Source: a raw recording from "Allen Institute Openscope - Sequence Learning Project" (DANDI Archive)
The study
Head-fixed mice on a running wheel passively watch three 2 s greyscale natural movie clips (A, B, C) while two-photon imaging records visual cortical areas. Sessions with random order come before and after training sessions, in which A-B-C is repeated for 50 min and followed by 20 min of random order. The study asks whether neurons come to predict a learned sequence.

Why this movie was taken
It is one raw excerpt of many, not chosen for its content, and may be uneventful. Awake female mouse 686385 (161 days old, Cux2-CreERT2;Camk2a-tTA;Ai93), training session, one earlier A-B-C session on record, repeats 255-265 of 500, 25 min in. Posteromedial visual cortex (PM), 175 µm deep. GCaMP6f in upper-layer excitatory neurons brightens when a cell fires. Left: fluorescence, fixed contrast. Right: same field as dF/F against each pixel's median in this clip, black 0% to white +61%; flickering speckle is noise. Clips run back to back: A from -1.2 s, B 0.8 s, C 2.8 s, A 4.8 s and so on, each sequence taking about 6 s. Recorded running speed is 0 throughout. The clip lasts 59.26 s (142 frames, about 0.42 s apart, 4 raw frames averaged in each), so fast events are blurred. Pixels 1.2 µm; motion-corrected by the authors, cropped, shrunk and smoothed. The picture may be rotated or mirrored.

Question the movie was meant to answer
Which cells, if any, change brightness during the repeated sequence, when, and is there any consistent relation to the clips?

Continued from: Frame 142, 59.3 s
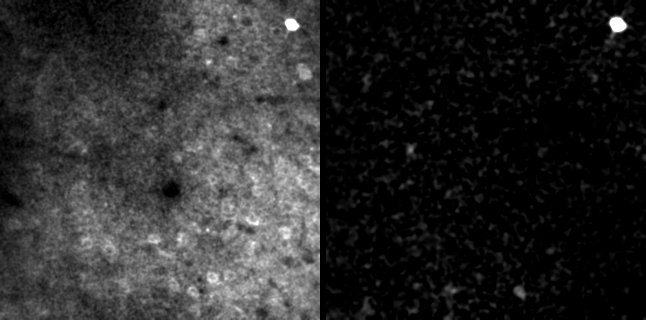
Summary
Layer 2/3 excitatory neurons in PM receive visual and feedback input under local inhibition. Their spikes admit calcium, which GCaMP6f reports as a rapid rise and slower decay. From 0 to 59.3 s, firing stayed sparse: one or a few neurons burst, cleared most of their calcium within about 0.4-1.5 s, and others took over. Much of this turnover followed the clips. The corner soma saturated the display after all ten C-to-A changes (first saturated frame 5.0, 10.9, 17.2, 23.1, 29.0, 35.3, 41.2, 47.1, 53.4 and 59.3 s). Other cells repeated at fixed phases of A, B or C on some passes.

The diffuse background rose in B and fell in A on most cycles, probably from neuropil, with perhaps some stray screen light. Resting somata and vessels kept their pattern throughout, so axial motion explains little of what was seen. The corner soma clips the display on every pass, so strengthening across repeats cannot be judged for it.

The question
Yes for a minority of cells. The corner soma rises in the frame at A's onset or the next one, on ten of ten passes, and is silent a frame earlier. The border neuron rises about 1 s into B and a shaded soma 0.4-1.1 s into B, each clearly in eight of ten Bs. The edge soma fires about 0.5 s into C in five of ten. A small structure near the round vessel (seven of ten) and a nearby soma (six of ten) fire about 1.5-1.9 s into C. One soma fires 1.5-1.8 s into A in five of ten. Of 12 sites active in at least four cycles, nine were phase-locked more than expected from randomly shifted cycles.

Fixed order alone cannot separate a response from a prediction. In a random-order recording of the same field six days later, what appears to be the corner soma still fired at every A, after B, grey or A, and two late-C cells still fired late in C whatever followed. Both are thus best read as responses to the clips, without excluding prediction in other cells. Dim or brief responses could be missed.

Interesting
1. The corner soma marks the start of A reliably, while most clip-locked cells keep their phase but vary in strength or fail on some passes. In mouse V1, responses to repeated movies are likewise sparse episodes, stable in time but variable in gain across weeks (PMC8397750). The variation here is certain, the cause a guess: arousal or local inhibition. Pupil size and unsaturated traces across all 500 repeats would test it.

2. The border neuron's branches brighten with its soma at 25.6 and 49.6 s, both about 0.7 s into B, and fade first the second time. Back-propagating spikes seem likely, but dendritic spikes could contribute; moderate confidence. Fast multi-plane imaging with a structural label would separate them.

3. A soma near the edge of the brighter tissue stays bright throughout, with little dF/F change. It may express more indicator or hold higher resting calcium, or fire steadily, which a median baseline hides. Its brightness is certain, the cause unknown. A calcium-independent red label or targeted electrical recording would distinguish these.

